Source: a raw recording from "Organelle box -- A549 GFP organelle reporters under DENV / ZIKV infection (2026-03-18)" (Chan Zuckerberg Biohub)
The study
Live human lung adenocarcinoma A549 cells, each well carrying one GFP-tagged organelle marker, were imaged every 6 h on a spinning-disk confocal in two uninfected wells, one dengue-infected well and one Zika-infected well. With this marker there are 16 uninfected, 8 dengue and 9 Zika fields.

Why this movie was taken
It is one uninfected control field (well B2), part of a collection made to follow organelles with and without virus; it was not chosen for what it shows. Left: GFP-tagged TOMM70 (mitochondrial outer membrane), a maximum projection that may not span the cells' whole depth, shown with gamma 0.7 and fixed contrast; the brightest parts can saturate. Right: the same field in label-free phase, one plane, reconstructed from brightfield. There is no nuclear, membrane or infection channel. Scale 0.353 µm per pixel. Only 4 frames, at 0, 6, 12 and 18 h after the first, so cells can move, divide or detach unseen between frames. No correction for bleaching, drift or focus was added. Fields of one well may overlap and are not independent replicates.

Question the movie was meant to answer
Without virus, what do the mitochondrial network, cell shape and cell number look like over 18 h, and do they change, as a baseline for the infected wells?

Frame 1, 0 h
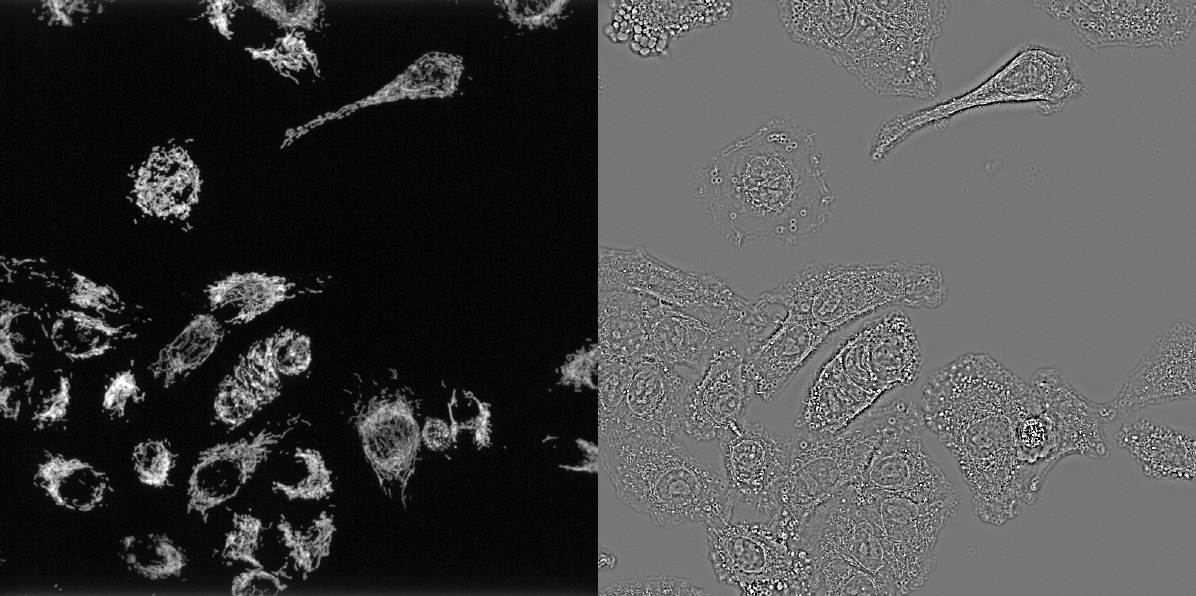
These A549 lung epithelial cells carry GFP on TOMM70, an outer-membrane receptor that helps bring proteins such as metabolite carriers into mitochondria. The marker shows where mitochondria are and what shape they take, not their membrane potential or respiration. Fusion, fission and transport along microtubules normally keep remodelling this network. In other work TOMM70 also links to antiviral MAVS signalling (PMC7583919), but this uninfected field asks only how network, shape and cell number vary without virus.

The cells are subconfluent, with a cohesive island beside open substrate. Most keep dense, largely tubular mitochondria around a dark nucleus, often heavier on one side, while the thin cell margins hold only scattered short pieces. One elongated cell has mitochondria aligned along its long tail, probably following microtubules; an isolated, broadly spread cell gathers its shorter ones over two closely apposed, lobed nuclear outlines, so it may be binucleate. Mixed tubules and fragments are therefore already part of the baseline; unstimulated A549 networks are moderately fragmented in other work too (PMC4673287).

One compact, phase-contrasted unit stacks mitochondria between at least three nucleus-like outlines, so it is a tight cluster or a multinucleate cell rather than a single pair. Where two spread cells meet sits a granular, blebbed body about 11 µm across, packed with punctate TOMM70: probably a dying cell. A grape-like, blebbed cell is cut by the field's edge; bright mitochondria show in the sliver of its interior, so blebbing alone does not mark it as dying.

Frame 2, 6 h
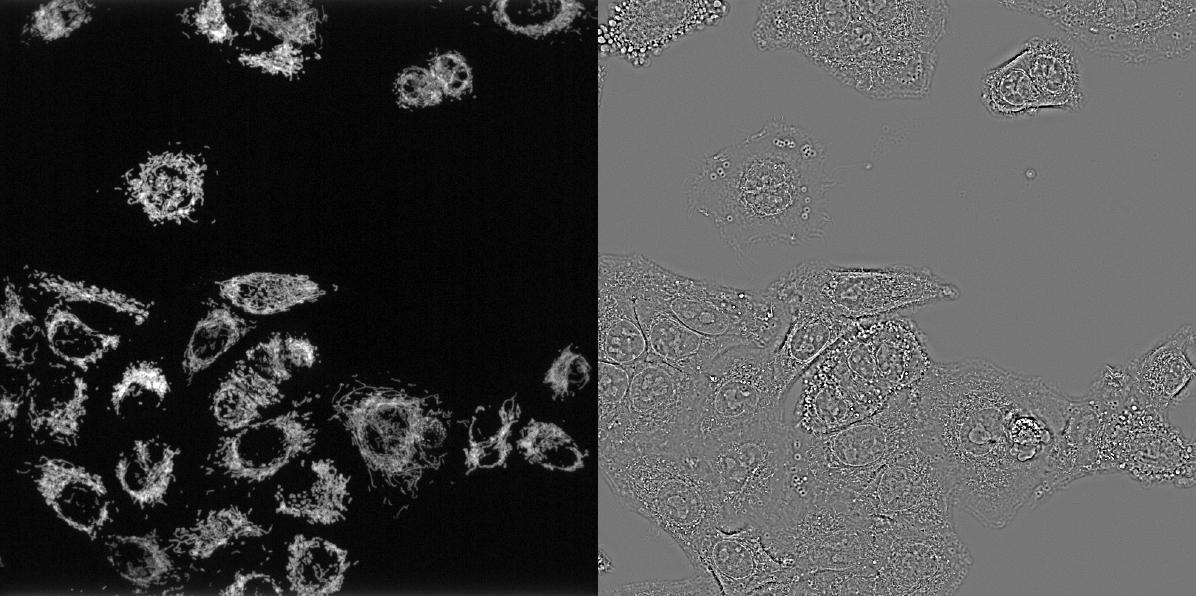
The uninfected cells keep dividing, spreading and remodelling their mitochondria. Where the lone tailed cell stood, two nuclei now lie side by side, each inside a ring of TOMM70-positive mitochondria. The tailed cell probably rounded up, divided and shared its network, although mitosis fell between frames; one smooth outline still surrounds both, so separation may be incomplete. The island's cells have flattened against one another and closed gaps, now joining the cells beyond it, while the isolated spread cell has barely moved.

Mitochondrial shape varies by cell. The broad cell at the island's edge sends long, curved tubules outward, whereas a neighbour has many short, rounded pieces, suggesting fission locally outpaces fusion. The compact unit stays together, with shorter mitochondria packed between its three nucleus-like outlines.

The punctate round body now lies within the broad cell's outline, its TOMM70 signal weaker; engulfment is possible, but so is overlap. The blebbed edge cell has moved further into view and carries a dense mitochondrial network beneath a margin that still blebs, so it is alive or at least intact, and its blebs may reflect cortical contraction or incomplete spreading.

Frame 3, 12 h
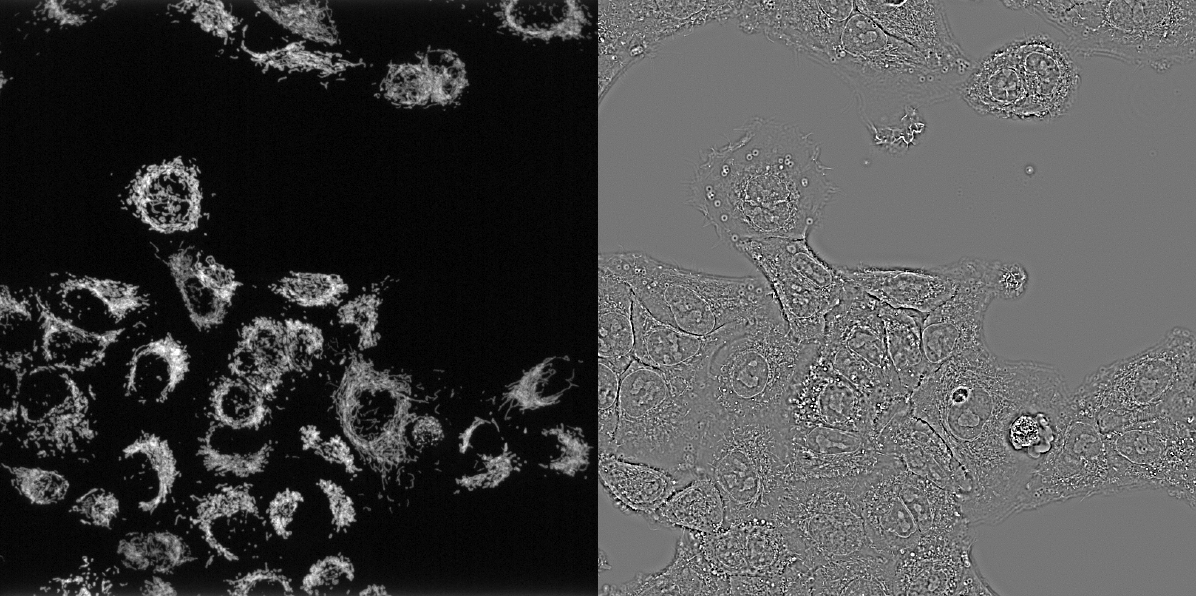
The island is gaining cells and its edges are advancing, so cells now cover about 61% of the field against 55% at 6 h. At its lower left, where one broad cell lay, two compact neighbours with sharp phase borders each carry a small mitochondrial cluster, probably daughters of a mitosis missed between frames. Just beneath them a dim cell has become two dim mitochondrial masses around two nuclei, still in one compact outline. Lower in the island two more nuclei lie pressed together with mitochondria on opposite sides. Two cells with overlapping networks, one dim and one bright, have extended from the upper margin to meet the isolated spread cell. In the group above, a cell pushes a thin lamella with a ruffled tip into open substrate, its mitochondria staying behind.

The compact unit has flattened, and borders now show between some of its nucleus-like regions, each partly ringed by TOMM70-positive mitochondria. It is better read as several tightly packed cells, though not every border is clear. The separate upper pair remains within one smooth outline, so incomplete cytokinesis is possible.

The blebs at the upper-left edge are gone and a flat, spread margin lies there, so blebbing was probably transient. The broad cell keeps its tubules extended, while crescents of shorter mitochondria persist in many neighbours. The round body still carries punctate TOMM70, leaving engulfment unproven.

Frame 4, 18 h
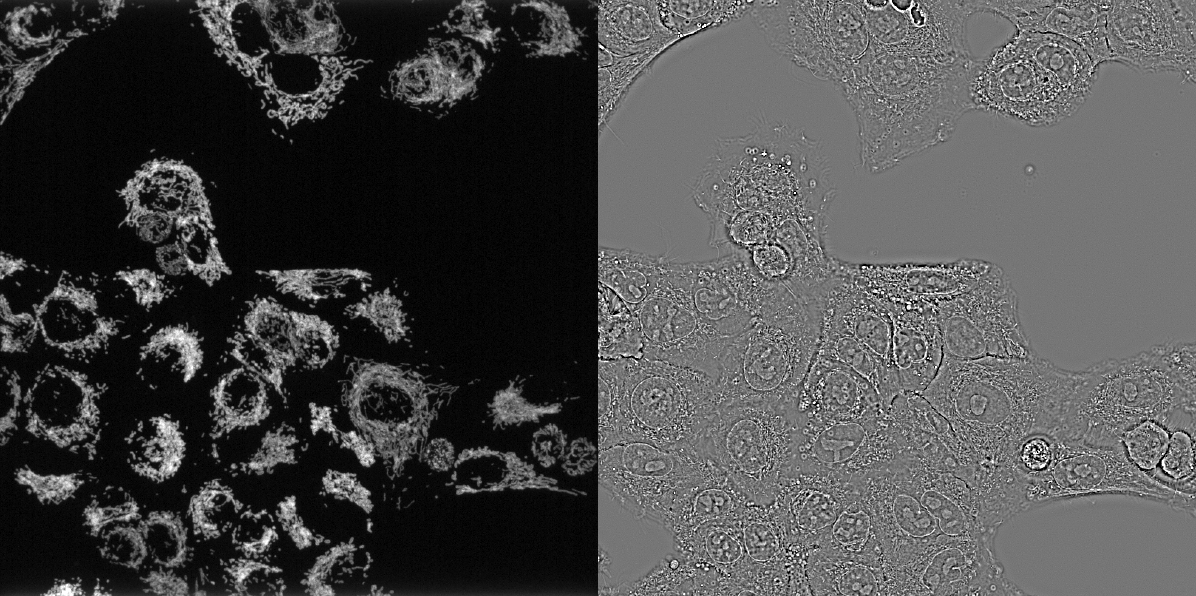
The uninfected population is still dividing and closing its gaps. Two sharply rounded pairs have appeared, one where the isolated spread cell meets the island and one in the group to the right. Each rounded cell holds a small TOMM70-positive ring, so they are probably recent daughters that have not yet respread. The pair beside the isolated cell is dim, like one of the two overlapping networks there at 12 h, consistent with daughters inheriting their parent's marker level, while the bright partner remains alongside. Low in the island, the two dim masses have separated into distinct rings around clear nuclei. The 12 h lower-left neighbours have flattened, losing their sharp borders.

In the upper group, a nucleus and its network have moved roughly 17 µm into the area the lamella covered at 12 h, opening the mitochondria around the nucleus: the cell's margin led and its contents followed. A cell at the island's taut free edge has lined its tubules up along it, probably following stretched microtubules. The upper nucleus pair still shares one outline, favouring a binucleate cell, and now abuts its neighbours. The punctate round body has lost its blebs and lies farther from the broad cell's nucleus, beside a neighbour, which fits a loose or overlying body better than one engulfed by the broad cell.

Across 18 h, crescents, rings, tubules and fragments coexist without population-wide fragmentation or collapse: the baseline for infected wells.

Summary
TOMM70-GFP marks the mitochondrial outer membrane, so it reports where mitochondria lie and what shape they take, not their membrane potential or respiration. Fusion, fission and transport along microtubules are known to remodel this network, and cells share it out at division.

At 0 h the A549 cells form a loose island with scattered neighbours, and tubules, perinuclear crescents and short pieces already coexist. By 6 h two touching mitochondrial rings replace a tailed cell, probably after an unseen mitosis, and the island joins the right-hand group. At 12 h it contains more, smaller cells, including several probable daughter pairs, and it has reached the isolated spread cell. By 18 h two sharply rounded pairs, each cell with a TOMM70 ring, look like recent daughters, while other cells have flattened and an upper cell's nucleus and network have followed its lamella into open substrate.

Mitochondria follow these shape changes: compact cells hold rings, and spread cells extend tubules. One broad cell spread its network outward by 6 h and kept it extended. A heavily blebbed cell at the field's edge still held a network at 6 h, and no blebs remained there at 12 h.

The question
The movie answers this partly. The network stays mixed in all four frames, varying more between cells than over time, with no population-wide fragmentation or collapse. Cell shape does change: gaps inside the island close mainly by 6 h, then its edges advance, and the covered area rises from about 53% to 55%, 61% and 67%. Cell number appears to rise; by eye, nuclei and mitochondrial masses go from about 30 at 0 and 6 h to the low forties at 12 h and mid-to-upper forties at 18 h, including cells cut by the field's edge, although some cells may have migrated in. One other field of this well and one of the second uninfected well also fill in (68 to 84% and 60 to 81% covered). The baseline is therefore a growing, crowding culture, and infected wells should be compared at matched times and densities. Six-hour gaps, a single field followed closely, no nuclear marker and a projection that may miss depth prevent division or fission rates.

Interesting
1. Mitochondria line up beside taut free edges at 18 h, at the island's top, in the right-hand group and in the upper-left corner. Tension there may align the microtubules that carry them. The alignment is clear, the cause a guess. Imaging actin and tubulin, then inhibiting myosin II or depolymerising microtubules, would test it.

2. A round body about 11 µm across persists beside the broad cell from 0 to 18 h, packed with punctate TOMM70 and blebbed until 12 h. It is probably a dying cell: A549 mitochondria become punctate under a death ligand in other work (PMC4673287). By 18 h it lies farther from the broad cell's nucleus, so it more likely rests on the sheet than inside that cell; my confidence is low. Membrane, lysosome and caspase markers with z-stacks would separate these. Even a control field thus holds an example of extreme fragmentation.

3. The upper pair, probably born between 0 and 6 h, shares one smooth outline at 6, 12 and 18 h yet keeps two partly separate mitochondrial masses. Failed cytokinesis could leave one binucleate cell whose networks mix slowly; my confidence is moderate. Faster imaging with DNA and membrane markers would settle cell number, and photoactivating one mass would show mixing.

